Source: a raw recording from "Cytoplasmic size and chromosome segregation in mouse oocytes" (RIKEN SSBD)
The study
The authors make the cytoplasm of mouse oocytes smaller (halved) or larger (doubled), film controls alongside, and examine the spindle, which has no centrosomes, and the chromosomes during meiosis I.

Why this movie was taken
It is one of many recordings made to compare oocytes of different cytoplasmic size. Whether this oocyte is halved, doubled or a control was not recorded, and it was not chosen for what it shows, so it may be uneventful. Left panel: confocal fluorescence, a maximum projection of 11 planes 4 µm apart, so depth is lost. The archive names no markers: green (EGFP channel) is probably spindle microtubules and magenta (mCherry channel) probably chromosomes, both inferred. Right panel: transmitted light, middle plane only. The field is 53 µm wide (0.119 µm per pixel). There are 200 frames about 5.04 min apart, from 0 to 1003 min; the meiotic stage at time 0 is not recorded. Nineteen frames are missing and black. Whole-field jumps are probably the microscope re-centring. Images are smoothed, gamma 0.8, with fixed contrast per channel, so a weak channel can show mostly background; bleaching is uncorrected.

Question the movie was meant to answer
How do the spindle and chromosomes behave over time in this oocyte, and does this depend on cytoplasmic size?

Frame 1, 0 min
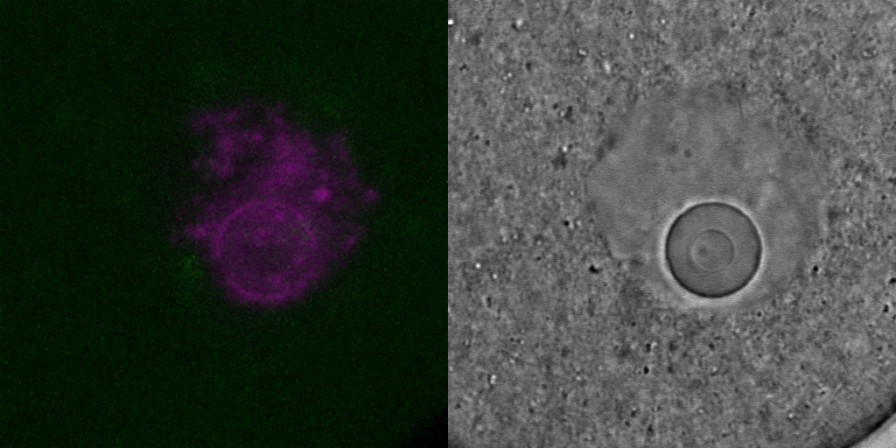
This mouse oocyte is still at, or just leaving, the prophase I arrest. Its large nucleus, the germinal vesicle, still excludes cytoplasmic granules and holds one compact nucleolus about 11 µm across. The probable chromosome marker rims that nucleolus and extends in clumps and strands through the nucleoplasm, so the bivalents have not yet condensed into separate bodies. The rim resembles the surrounded-nucleolus arrangement of fully grown, meiotically competent oocytes. The nuclear outline is uneven, which may precede envelope breakdown, but one frame cannot show that.

In mouse oocytes generally, high cAMP holds CDK1 inactive. When it falls, CDK1 dissolves the envelope and nucleolus and the chromosomes condense. With no centrosomes, many acentriolar microtubule-organizing centers (MTOCs), together with Ran-GTP around chromatin, build a microtubule ball that becomes bipolar over hours. Chromosomes align, then homologues separate as a polar body is extruded.

Here the probable microtubule marker is weak and diffuse, with no spindle; a faint patch beside the nucleus, near the nucleolus, is probably an MTOC. The experiment asks whether cytoplasmic volume, which sets the supply and dilution of spindle and checkpoint factors, alters spindle assembly, alignment and anaphase timing. This oocyte's size class is unknown.

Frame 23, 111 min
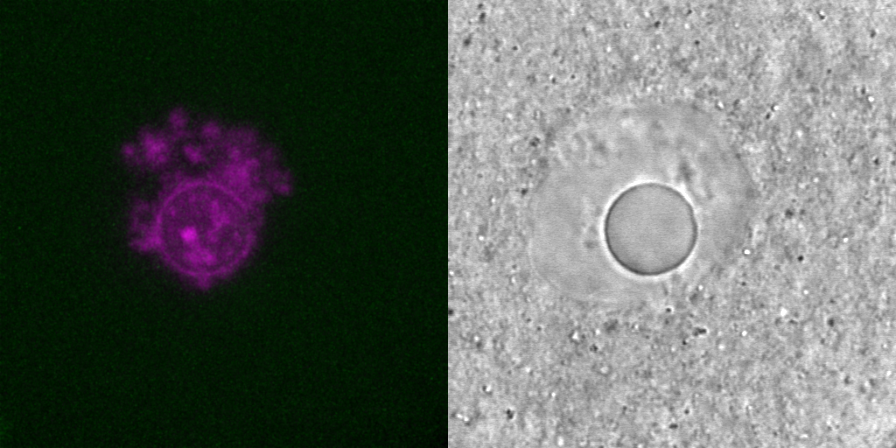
The oocyte is still in prophase, but nearing meiotic entry: its chromatin is condensing inside a nucleus that still works as a barrier. Through 91 min the chromatin rearranges only modestly. By 111 min the probable chromosome marker is brighter and gathered into discrete clumps around and over the nucleolus. Rising CDK1 activity, with condensin loading, is the likely cause, though it is not measured here. The chromatin territory spans about 24–26 µm through 106 min and looks narrower, about 21 µm, only in the last frame, so focus or rotation probably explains the narrowing.

The nucleus still excludes granules and the probable microtubule marker at 111 min, so its faint edge in transmitted light does not mean that the envelope has opened. The nucleolus keeps a width of about 10–11 µm. Its inner vacuole-like body is visible until 96 min and absent from 101 min at more than one focus, so its loss is probably real and may be an early step of nucleolar disassembly.

The microtubule-nucleating sites change before any spindle forms. From about 10 to 35 min one bright focus lies over the nucleus, probably an MTOC on its envelope. It fades by 45–55 min and is gone by 65 min. From 101 min a separate focus appears far out in the cytoplasm, probably another MTOC.

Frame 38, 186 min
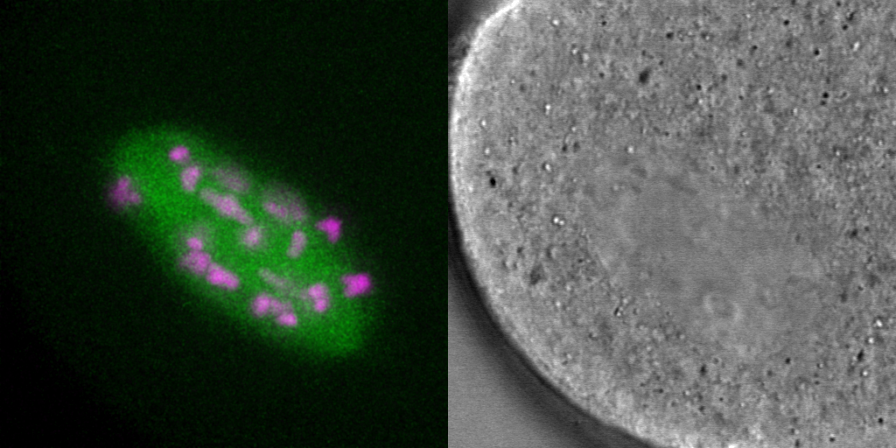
The oocyte has entered meiosis I and built an elongated spindle within about an hour of losing its nucleus. At 121 min the chromatin was thread-like around a nucleolus shrunk to about 9 µm, and the nucleus still excluded the probable microtubule marker. By 126 min nucleolus and nuclear edge were gone and the marker had entered the chromatin region, so the envelope opened within one five-minute step, as expected if CDK1 activity surged. By 136 min the chromosomes had drawn into a tight cluster about 17 µm across.

Small foci of the probable microtubule marker gathered beside the chromatin at 121–131 min, probably MTOCs. The marker rose among the chromosomes from 136 min and was plain by 141 min, consistent with chromatin-driven (Ran-GTP) and MTOC nucleation. By 161 min the array was already about 28 by 15 µm with one pointed end, and by 186 min it was roughly 36 by 15 µm with broad, blunt ends, excluding granules. Other mouse oocytes take 4–6 h to form the meiosis I spindle [PMC7253481], so this array elongated early, although its shape does not prove two organised poles. Antiparallel sliding by kinesin-5 probably lengthens it.

Condensed bivalents spread along its length, many near its surface, with no metaphase plate, so elongation precedes alignment. The spindle now lies nearer the cortex, but elongation or oocyte rotation could explain this without migration.

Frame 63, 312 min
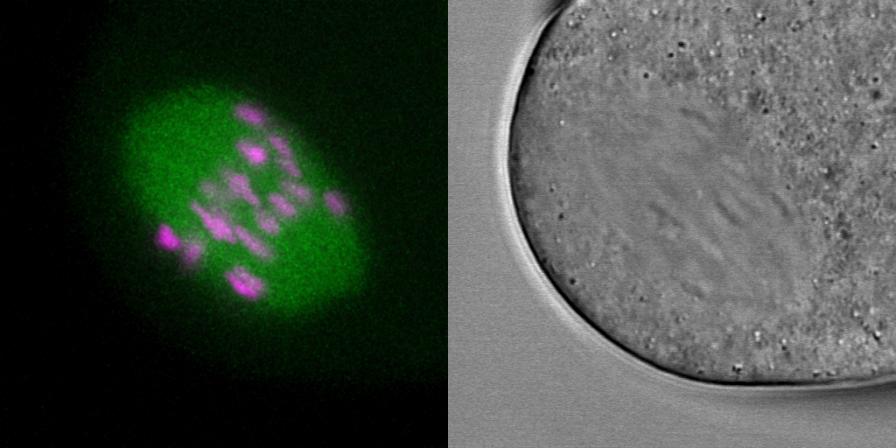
The oocyte is bringing its bivalents to the spindle equator and putting them under bipolar tension, so it is in late prometaphase I. At 227 min chromosomes still lay toward both ends and along the surface. Most had moved inward by 272 min, and by 292 min the last one near a pole had joined an equatorial belt about 15 µm deep, down from about 28 µm at 186 min. Many bivalents are now rods parallel to the spindle axis, as expected when opposite kinetochores pull against intact chiasmata. Chromokinesins and kinetochore-microtubule attachments probably drive this. The belt did not tighten further by 312 min, and no homologues have separated.

The spindle lengthened to about 40 µm near 207–227 min, then became a stout barrel of roughly 34 by 22 µm, supporting elongation before alignment. Its nearer pole now lies closer to the cortex, perhaps by actin-dependent migration, although oocyte reshaping and rotation remain possible. A surface dent at 207–227 min vanished and was not polar body extrusion.

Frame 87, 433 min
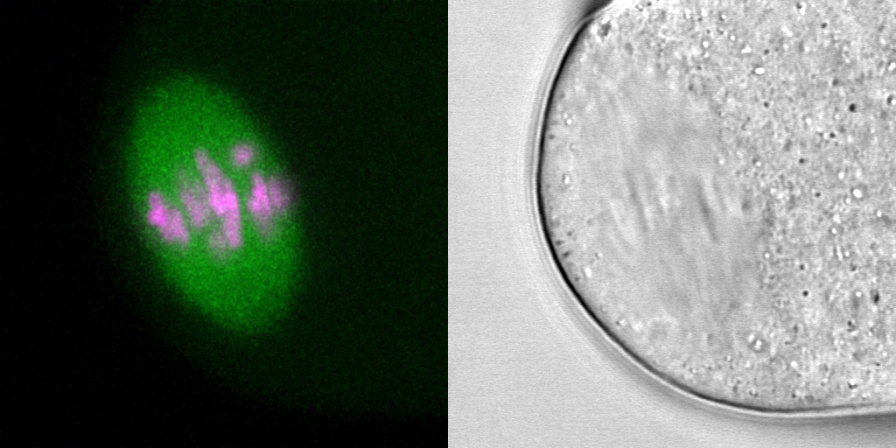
The oocyte first lost order at its spindle equator, then regained it, ending near metaphase I. By 328–333 min the chromosome spread along the axis had widened from about 18 to 22 µm, with two bivalents well toward the pole farther from the cortex. At 353 min another sat far toward the opposite pole, and several remained scattered at 368–373 min. The equatorial belt was therefore unstable. This fits the known meiosis I pattern, in which Aurora B/C stays close to kinetochores even on stretched bivalents, so attachments are repeatedly released and remade [PMC7363986], though attachments are not visible here.

Realignment was quicker. Between 373 and 393 min the spread fell from about 18 to 13 µm, and it stayed near 13–14 µm through 433 min, with one bivalent slightly off the plate. Much of that depth is the length of the bivalents themselves, which lie as rods parallel to the axis and so are probably under tension. No homologues have separated, about five hours after nuclear loss.

The spindle narrowed slightly, to roughly 30 by 18 µm, and its axis turned by about 25–30°, closer to parallel with the nearby cortex. Anchored pole movement or whole-oocyte rotation could explain this.

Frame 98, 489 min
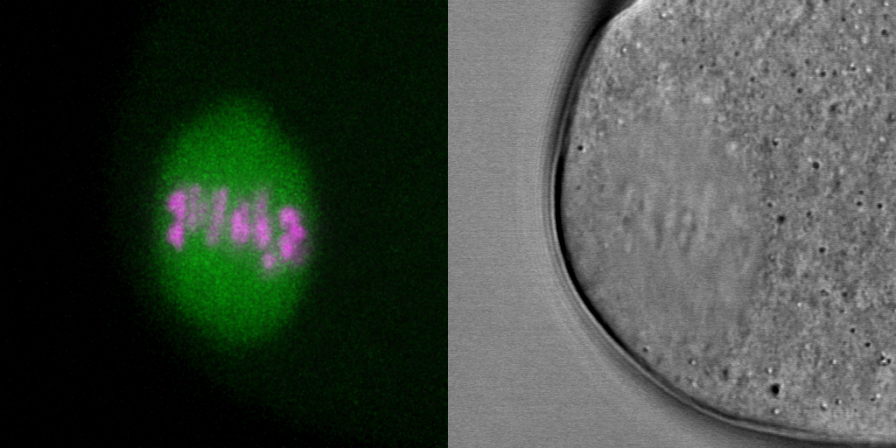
The oocyte is holding near metaphase I while it corrects the last misplaced bivalents, and it ends with its most orderly plate so far. The off-plate bivalent from 433 min was still displaced at 444 min and had probably closed up with its neighbours by 464 min, but at 479 min another protruded toward the opposite pole. By 489 min most bivalents form one row only about 7–8 µm deep, with a small chromosome body just outside it. This continued movement suggests kinetochore attachments are still being adjusted, while the rods parallel to the spindle axis and two-lobed shapes fit homologues pulled apart against intact chiasmata.

No homologues have separated about six hours after nuclear loss. The spindle checkpoint, or slow APC/C activation, may be delaying separase; neither is visible. The spindle shortened slightly to roughly 30 by 19 µm, and by 464 min lay nearly parallel to the adjacent cortex. In this projection neither pole points into that cortex, the usual arrangement for polar body extrusion.

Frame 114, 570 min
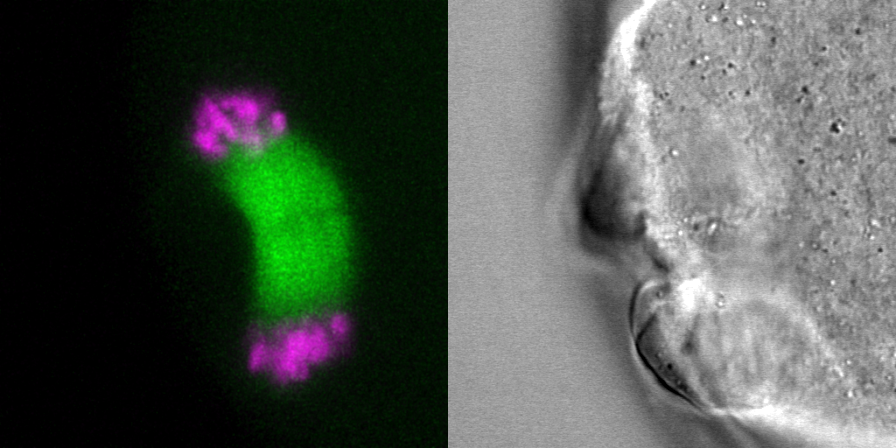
The oocyte has passed into anaphase I and is probably starting cytokinesis. Its tidy 489 min plate was temporary: one bivalent strayed toward a pole at 494–504 min and bivalents spread over about 16 µm at 509–514 min, before regrouping within about 13–14 µm by 544–549 min. By 554 min homologues had split into two sets about 10 µm apart, roughly seven hours after nuclear loss, with one chromosome body between them. APC/C probably activated separase, which cut arm cohesin.

The spindle lengthened by about 4 µm, from roughly 27 to 31 µm, in the same five minutes as the first separation, so spindle elongation probably added to chromosome-to-pole movement from the start. The sets were about 19 µm apart at 559 min and 28 µm at 570 min, with none left behind visibly. Between them the probable microtubule marker fills a bright, curved midzone, where antiparallel sliding probably contributes.

The cortex buckles inward beside the spindle's concave side, between two bulges: one appears beside one chromosome set by 559 min, and a second swells on the other set's side by 570 min. Other mouse oocytes whose anaphase spindles lie off-centre and not perpendicular to the cortex also furrow first on the near side [PMC6168559]. Which bulge will become the polar body is not yet clear, and abscission is not visible.

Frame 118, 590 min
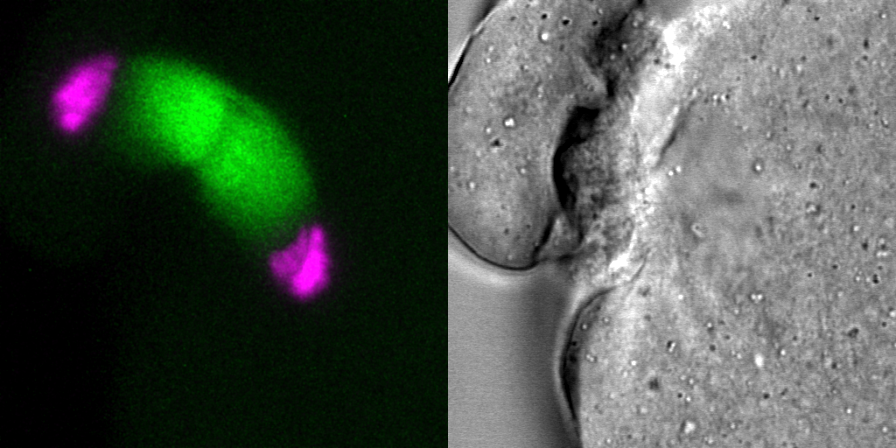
The oocyte is moving from late anaphase I into telophase and cytokinesis, and dividing into two granule-containing parts. The chromosome sets move apart from about 28 to 33 µm and compact from loose clusters into dense, narrow masses. The spindle ends nearest them lose probable microtubule signal, while the midzone stays bright and bent, consistent with polar disassembly as central antiparallel bundles persist. A dark line across that midzone sharpens and meets a notch on the concave side, suggesting an overlap zone packed with proteins that exclude the label, as at midbodies elsewhere. The midzone is still roughly 8–10 µm wide there, so abscission is not apparent.

The two bulges now have different fates. The one beside the first set is still rounded at 575 min but has broadened into the main oocyte by 585–590 min. The other enlarges from 575 min into a lobe beyond the furrow that holds the opposite set, as the spindle swings around. Another oocyte of this set likewise raised two bulges over a near-parallel anaphase spindle and kept only one. The pole that drives and holds its protrusion probably decides which part becomes the polar body. The lobe, at least 20 by 30 µm, looks large for a polar body.

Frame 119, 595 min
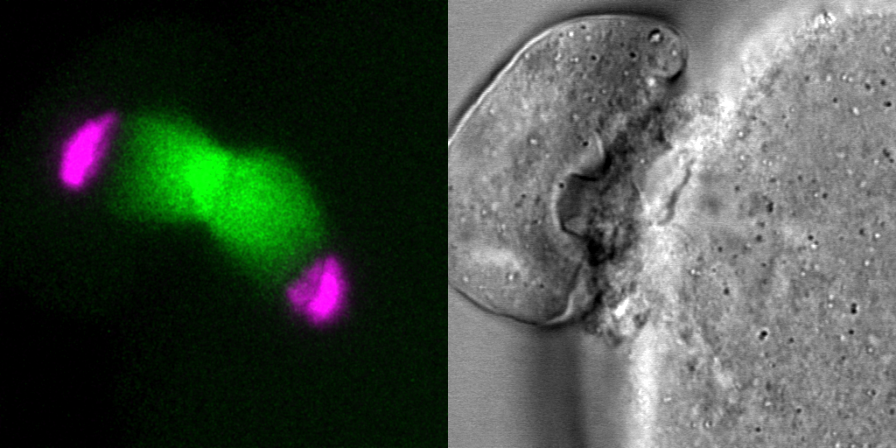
The oocyte's cytokinetic furrow is now pinching the central spindle from both sides. At 590 min the midzone was indented only on its concave side. By 595 min a notch has appeared on the convex side too, giving an hourglass with a waist about 9 µm wide. An actomyosin ring, guided by RhoA activation at the central spindle, probably drives this, though neither is labelled.

The chromosome sets stay about 32–33 µm apart, so anaphase elongation has probably stalled or ended while constriction continues. The lobe's chromatin packs into a denser, narrower plate. The probable microtubule marker is brightest beside the waist, consistent with antiparallel bundles being compacted into a future midbody; the waist is still too broad for abscission.

With more of it in view, the lobe is at least about 28 by 37 µm, with a rounded end separated from the oocyte by a cleft. Each part holds one chromosome set, supporting an unusually large first polar body.

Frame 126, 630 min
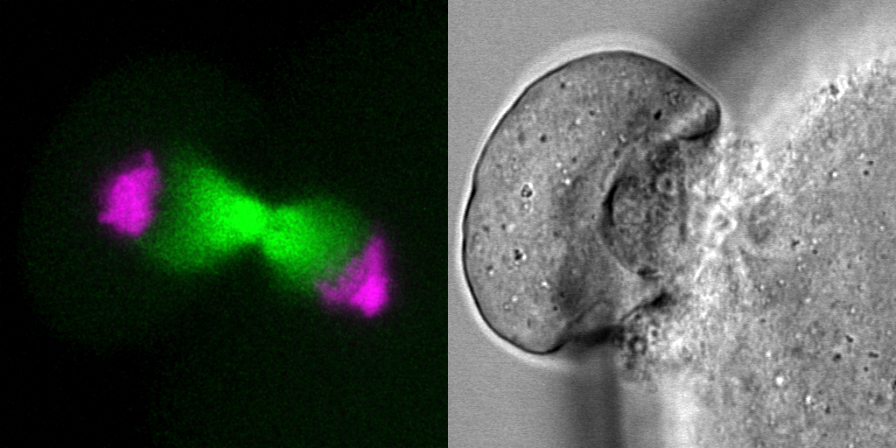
The oocyte's furrow is squeezing its central spindle toward a midbody, while both chromosome sets loosen again. The waist of the probable microtubule array narrows from about 9 to 4 µm, mostly by 620 min, and its halves taper into two opposed cones. A probable actomyosin ring is likely gathering the antiparallel bundles. A dark seam still divides the midzone, but label continues on both sides of it, so abscission is not shown.

The sets draw in slightly, from about 32 to 29 µm, and the spindle straightens, so anaphase elongation has ended. The dense plates broaden into ragged, dimmer masses from about 615 min. In other mouse oocytes, chromosomes pass to meiosis II without forming a nucleus, so this may be early individualisation for the next spindle; tilt or bleaching could contribute.

The lobe's surface creases at 600–605 min, then rounds up. Now fully in view, the lobe spans about 30 by 36 µm, strengthening the case for an unusually large polar body.

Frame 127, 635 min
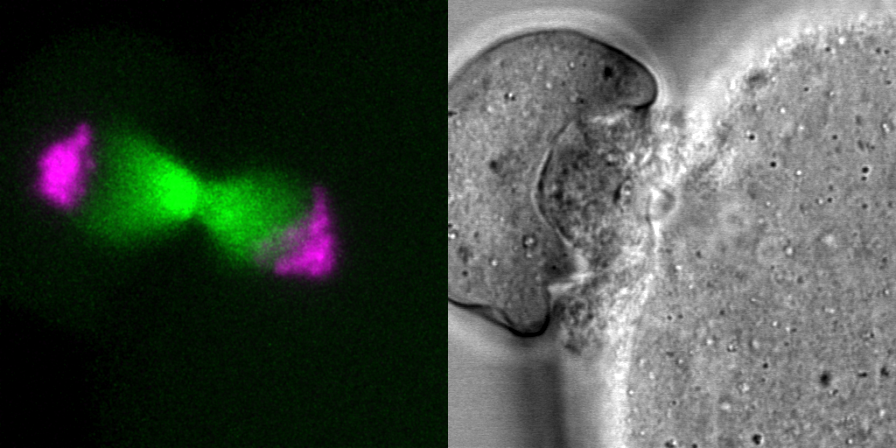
The oocyte is holding its late-telophase arrangement: cytokinesis has nearly closed around the central spindle but is not visibly complete. The waist of the probable microtubule array is about 3–4 µm wide, little different from 630 min, so the fast constriction before 620 min has given way to a slow phase. This is expected once the probable actomyosin ring meets tightly packed antiparallel bundles. The label stays brightest in a knob on the lobe side of the seam and continues into the oocyte's half, so abscission is not shown.

The chromosome sets remain about 30 µm apart, ragged and without visible nuclei, consistent with no further anaphase elongation.

The oocyte's edge facing the lobe now looks sharper and runs up to a small round body beside the waist, which could mark the division site. A focus change could explain this clarity. The lobe's inner face is deeply concave in this plane, so the "rounds up" description at 630 min fits only its outer surface, and its outline may overstate its volume.

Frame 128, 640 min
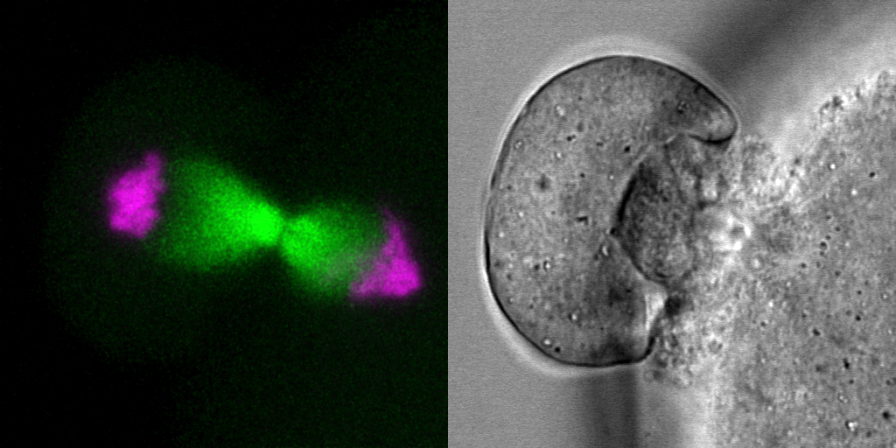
The oocyte is still in late telophase, held together by a thin central-spindle bridge that is maturing toward a midbody. The waist of the probable microtubule array is about 3–4 µm wide, close to its 635 min size. The dark seam now cuts more cleanly between the two cones, and label is brightest on the lobe side. This suggests that the overlap zone is compacting and probably filling with proteins that exclude the label, though tilt could also sharpen the seam. Abscission is not shown. The chromosome sets stay about 31 µm apart and ragged, with no nuclei visible.

In transmitted light, the refractile body again sits at the waist, so it may be the bridge itself. The oocyte's edge has blurred, so its clarity at 635 min was probably focus. The lobe-side cone projects over the granular material in the lobe's hollow, which may be cytoplasm joining the two parts or may lie above or below the spindle.

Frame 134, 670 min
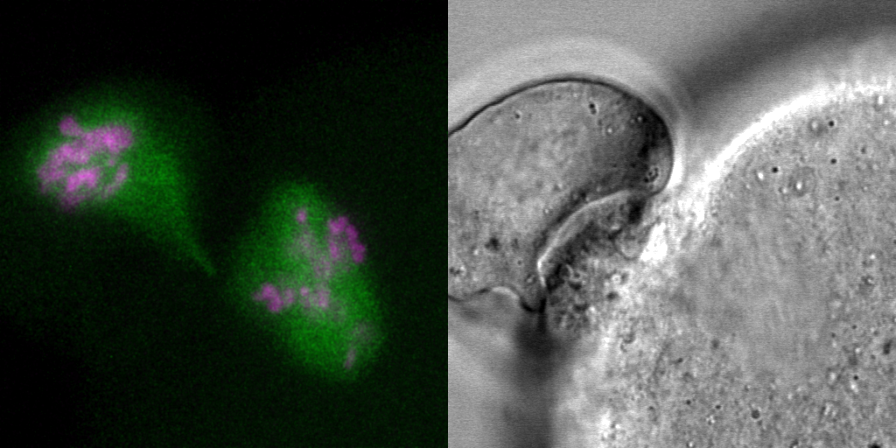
The oocyte is leaving telophase and starting a meiosis II spindle without forming a nucleus. From 645 min its chromosomes loosen, and by 660 min they are scattered individually through the probable microtubule array on its side. That array has grown from a small cone into a mass about 25 by 14 µm, no longer aligned with the old spindle, with chromosomes in separate groups and no plate. CDK1 reactivation probably keeps them condensed while Ran-GTP and MTOCs reorganise the microtubules. This supports the individualisation suggested at 630 min.

The central spindle is being dismantled. The bright label beside the seam fades, and by 655–660 min a gap separates its halves, leaving a thin tail on the lobe side. A membrane bridge or label-excluding midbody may persist, so abscission remains unproven.

The lobe's chromatin follows later, opening into strands from 660 min as label spreads around it. The lobe probably retains enough cytoplasmic factors to attempt its own meiosis II-like array, though no bipolar spindle is visible there.

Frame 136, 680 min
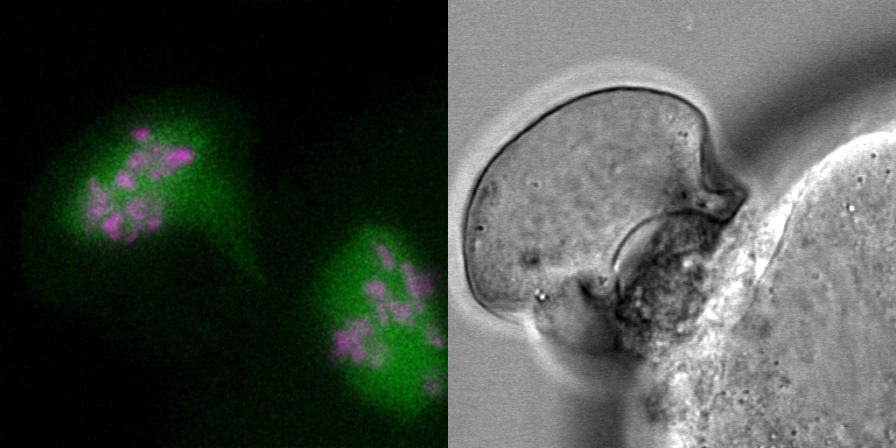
The lobe's chromosomes are now individualising, following the oocyte's by roughly 15–20 min. At 670 min they were a strand-filled mass about 12 µm long; by 680 min many are separate, still condensed bodies spread over about 15 µm, with the probable microtubule marker around them. The lobe therefore shows no sign of rebuilding a nucleus, which suggests that it inherited enough CDK1 activity to stay in M phase. Its array has no clear poles.

The oocyte's chromosomes shift within their blunt, dense array but form no plate, as expected of an early meiosis II spindle still gaining bipolarity; part now lies beyond the field.

The central-spindle remnant continues to disassemble: the lobe's tail dims, and the label-free gap widens from about 3 to 6 µm. The lobe's shoulder beside the oocyte creases at 675 min and becomes a pointed corner by 680 min, probably through cortical contraction, although rotation or focus could contribute. Abscission remains unresolved.

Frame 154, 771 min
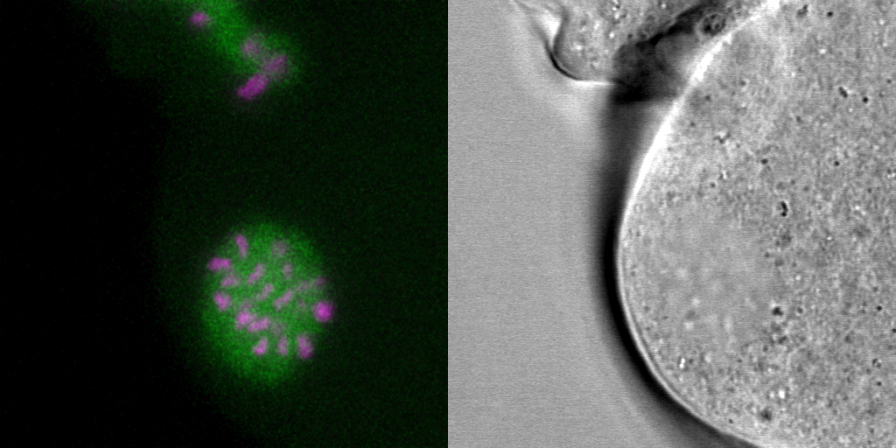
The oocyte rapidly forms a meiosis II spindle, while its lobe fails to form an ordered one. By 685–690 min all but one of the oocyte's scattered chromosomes have joined an equatorial plate; the last lies near a pole, is just outside the plate at 696 min and has joined by 701 min, when the plate is about 8 µm deep. The barrel around it is roughly 22 by 15 µm, much shorter than the meiosis I spindle. Such speed is expected: other mouse oocytes form the meiosis II spindle in under an hour, helped by spindle factors such as Prc1, HSET and Kif11 that have risen by then [PMC7253481].

The plate persists through 731 min, consistent with bipolar attachment of sister kinetochores, then looks broader from 736–741 min. By 771 min about 20 discrete bodies, matching the expected dyad number, spread over about 14 µm, close to the plate's width. The spindle has probably tilted to show its plate obliquely, although renewed misalignment is possible. No anaphase is visible; mouse oocytes normally arrest at metaphase II through Emi2 inhibition of APC/C.

The lobe's array stretches with chromosomes clustered at both ends, then is three-armed by 731–741 min, suggesting poor pole focusing. Its surface folds deeply, probably through cortical contraction, and the 680 min corner proves transient. The central-spindle tail is almost gone by 696 min; abscission remains unproven.

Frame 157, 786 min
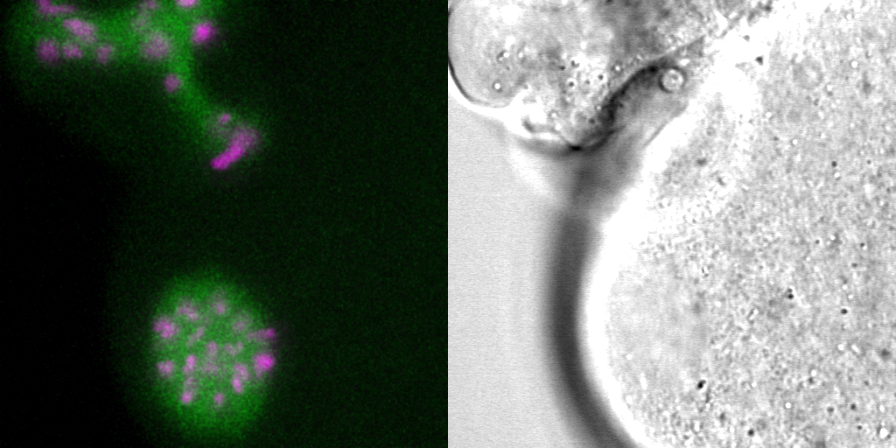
The oocyte is holding its meiosis II chromosomes in what now looks like a plate seen nearly face-on, so the renewed misalignment considered at 771 min becomes less likely. About 20 condensed bodies stay within a disc roughly 13–14 µm across, and at 781 min many were also visible as pale bodies in the single transmitted-light plane, within the granule-poor spindle zone. That is expected if the plate lies close to the image plane. The probable microtubule array still looks slightly elongated, about 15 by 20 µm, so the tilt may be incomplete. No anaphase is seen, consistent with metaphase II arrest.

The lobe, back in view, still carries a branched array. Its chromosomes stay condensed but are split among separate clusters, including a bar about 5 µm long at the tip of one arm, which suggests continuing failure to form a single bipolar axis. This tip projects near the oocyte's edge; without depth, overlap cannot be distinguished from a persistent cytoplasmic connection.

